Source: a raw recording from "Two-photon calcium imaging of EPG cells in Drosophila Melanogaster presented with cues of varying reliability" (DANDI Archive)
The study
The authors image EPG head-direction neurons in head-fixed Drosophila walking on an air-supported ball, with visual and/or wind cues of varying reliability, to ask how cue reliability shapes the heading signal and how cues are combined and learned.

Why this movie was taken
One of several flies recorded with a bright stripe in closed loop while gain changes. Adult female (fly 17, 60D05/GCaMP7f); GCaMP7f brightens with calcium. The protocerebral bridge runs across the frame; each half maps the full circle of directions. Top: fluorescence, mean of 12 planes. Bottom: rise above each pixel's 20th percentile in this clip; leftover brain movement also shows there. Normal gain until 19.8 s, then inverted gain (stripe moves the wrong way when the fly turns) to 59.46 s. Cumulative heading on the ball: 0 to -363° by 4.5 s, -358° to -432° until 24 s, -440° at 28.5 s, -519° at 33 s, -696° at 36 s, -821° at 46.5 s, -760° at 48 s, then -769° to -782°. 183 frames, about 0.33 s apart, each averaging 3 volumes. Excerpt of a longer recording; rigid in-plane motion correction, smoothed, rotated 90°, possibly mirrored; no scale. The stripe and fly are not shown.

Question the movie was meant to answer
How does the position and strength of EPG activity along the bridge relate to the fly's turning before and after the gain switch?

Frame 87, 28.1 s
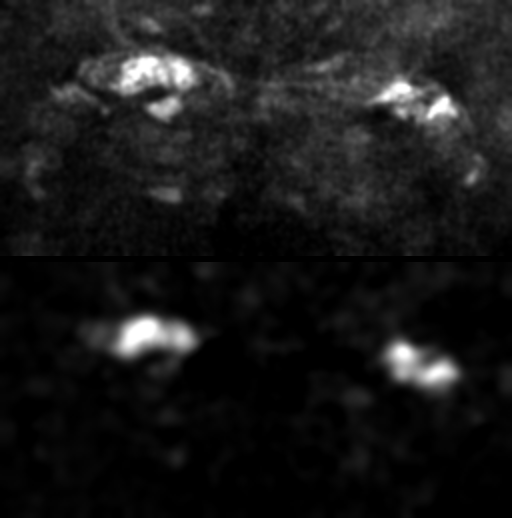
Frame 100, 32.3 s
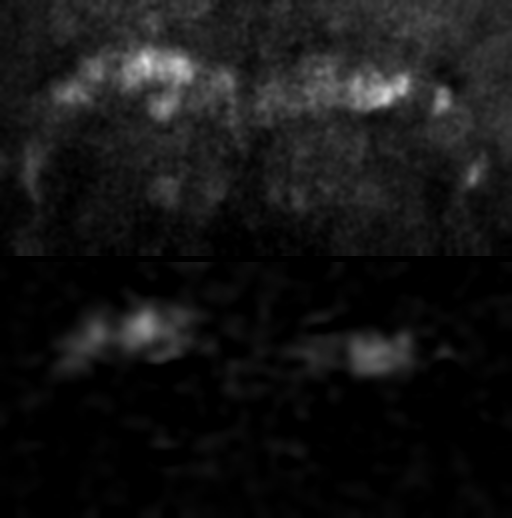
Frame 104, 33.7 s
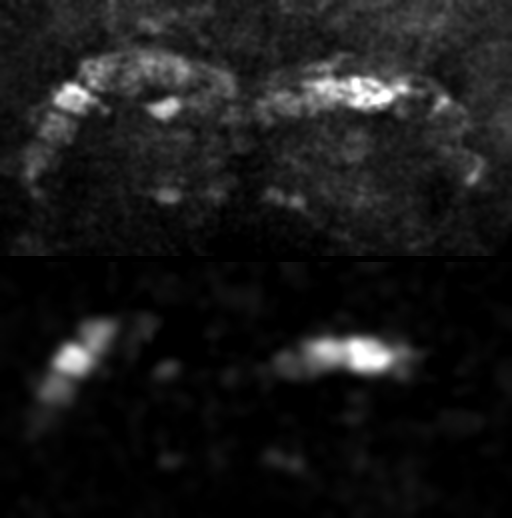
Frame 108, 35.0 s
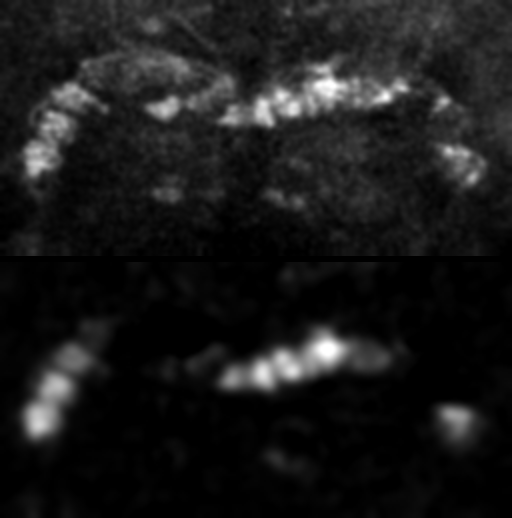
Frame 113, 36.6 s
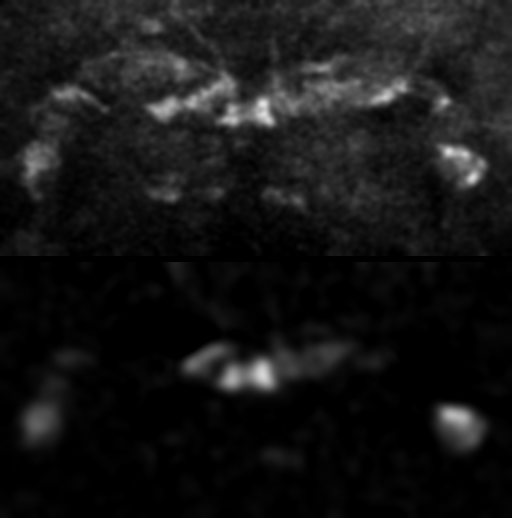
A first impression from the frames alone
The compass runs about one full lap backwards from the first turn after inversion, with no visible transition. Seen: negative turns carry the bump one way in the opening lap (0-4.9 s) and the opposite way at 24.5-46.4 s. In the fast turn the first half's activity passes from midway through the outer end (33.7-36.6 s), so the path, not only the endpoint, is reversed. Established: PEN neurons push the bump according to self-motion, and ring neurons anchor it to visual cues. Inference: the stripe overrides PEN drive at once and at nearly full gain, even in the fastest turn, when PEN drive should be strongest. A weighted compromise should have given a slower or smaller reversal. The dominance is strong, but visual control is already known, and the summary says another fly kept its normal sign. The open question is what makes one fly follow vision and another follow self-motion.

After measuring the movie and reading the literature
Fly's compass follows a stripe turning backwards
After the stripe was set to move the wrong way, one fly's compass signal ran backwards for about a lap relative to the fly's turning, as the source paper describes for some flies, but the only large turn the other way was not followed.

Two tests that the interpretation needs are missing or went against it. Stripe position is not supplied, and at gain -1 it cannot be separated from ball velocity. The only large positive turn after inversion (+61°) was not followed in reverse (-7°).

What is seen in this fly is clear. From 24 to 46.5 s the ball turned -410° and the bump -432°, with left and right bridge halves agreeing. Large steps moved the bump in the reversed direction in 8/8 cases (p 0.008), 8/9 over the whole inverted part, and 0/9 before inversion; the first figure holds at three lags. In the fast turn the activity passes through the outer end of the left half, so the path is reversed as well as the endpoint. All eight large turns were in one direction, one of them barely moved the bump, and afterwards the bump drifted and jumped with the ball still.

Image processing is an unlikely cause. Averaging three volumes and twelve planes could hide a path only if the bump moved more than half a turn per frame; the largest step was 40° and mean ball speed never exceeded 140° per second. Rigid motion correction left shifts of at most 0.4 px. Subtraction of each pixel's 20th percentile cannot reverse direction (inference). Excerpting does matter: 40 s of an 800 s block cannot say whether the fly kept following the stripe, and the first reader's window stops just before the contrary turn.

The other movies are weaker than the pictures suggest. Of four testable flies under inverted gain, none is individually significant for reversal at the 20° threshold (6/8, 6/9, 17/25), and fly 28 significantly keeps the normal sign (2/19). The control is better: five of six normal-gain segments, this fly's included, show the expected opposite sign; fly 29 is unclear.

The best explanation is that the bump stayed tied to the stripe through a mapping formed during 15-20 minutes plus 200 s at normal gain. An equal compromise with self-motion is excluded, but a visual weight of about 0.8 or more is not distinguishable from complete dominance. Override of PEN drive is inferred; neither PEN nor ring neurons were imaged. 'At once' is untested, as the fly barely turned until 24 s.

The source paper reports this directly: in some flies the bump just tracked the visual cue, so that a right turn registered as a left turn, with a remapping index for 14 flies and bump width as its predictor. That also addresses the first reader's open question. Only the timing of the first turns in one fly is left. The observation is real; the finding is ordinary.

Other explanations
1. Weighted compromise with self-motion. With bump gain = 2w-1, the net ratio interval 0.74-1.78 and slope interval 0.62-1.20 give a visual weight above about 0.8. An equal compromise is excluded; a mild or turn-by-turn one is not (about 10%). Visual correction of position between 1.5 s samples would also give full net travel. 
2. Drift or a one-direction bias that happened to run with the negative turns: all 8 large steps are negative, and drift is real after 49 s. Against: matching speed, r 0.78 at 0.3 s lag in the window. About 3%. 
3. Wrap-around or tracking artefact: at most 40° per frame, halves agree; under 1%. 
4. Brain movement: at most 0.4 px; under 1%. 
5. Rapid remapping: would restore the normal sign, not reverse it; under 1%. 
6. Supplied heading actually stripe-based: the record says ball and the Methods take HD from the treadmill; about 1%.

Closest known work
Nearest, opened: PMC12321575, same dataset and phenomenon. Left over: only the timing of the first turns after the switch in one fly. 
PMC11365315 (opened): ring attractor model in which the external cue dominates at low, normal and high gain, said to agree with earlier fly recordings (Seelig and Jayaraman 2015); inverted gain not mentioned in the passages read. 
PMC4704792 (tried from memory for Seelig and Jayaraman 2015): not in the open collection, not read. 
PMC5440168 (opened): P-EN velocity signals, stripe gain fixed at 1, no conflict test found. 
PMC9729112 (opened by word search only): no match for 'inverted' or 'gain'. 
PMC12724720 (opened by word search only): no inverted-gain passage found.

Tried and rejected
Regression on both stripe and ball velocity: impossible here (collinear; no stripe trace). 
Onset latency: ball sampled every 1.5 s and fly still at the switch. 
Bump width versus sign: half-height width in the first 19.8 s 90° in this fly, 140° in fly 28, 110° in fly 26; in line with the paper's rule but three flies and crude widths are no test. 
Fly 27 near 18 s and fly 28 near 11 s: phase unwrapping unreliable where the bump is weak; net values not used, but step counts there may carry the error. 
Fly 27 inverted slope 0.36, interval -1.66 to 1.79; fly 26 inverted slope 0.37, -0.08 to 0.79: not claimed as repeats.

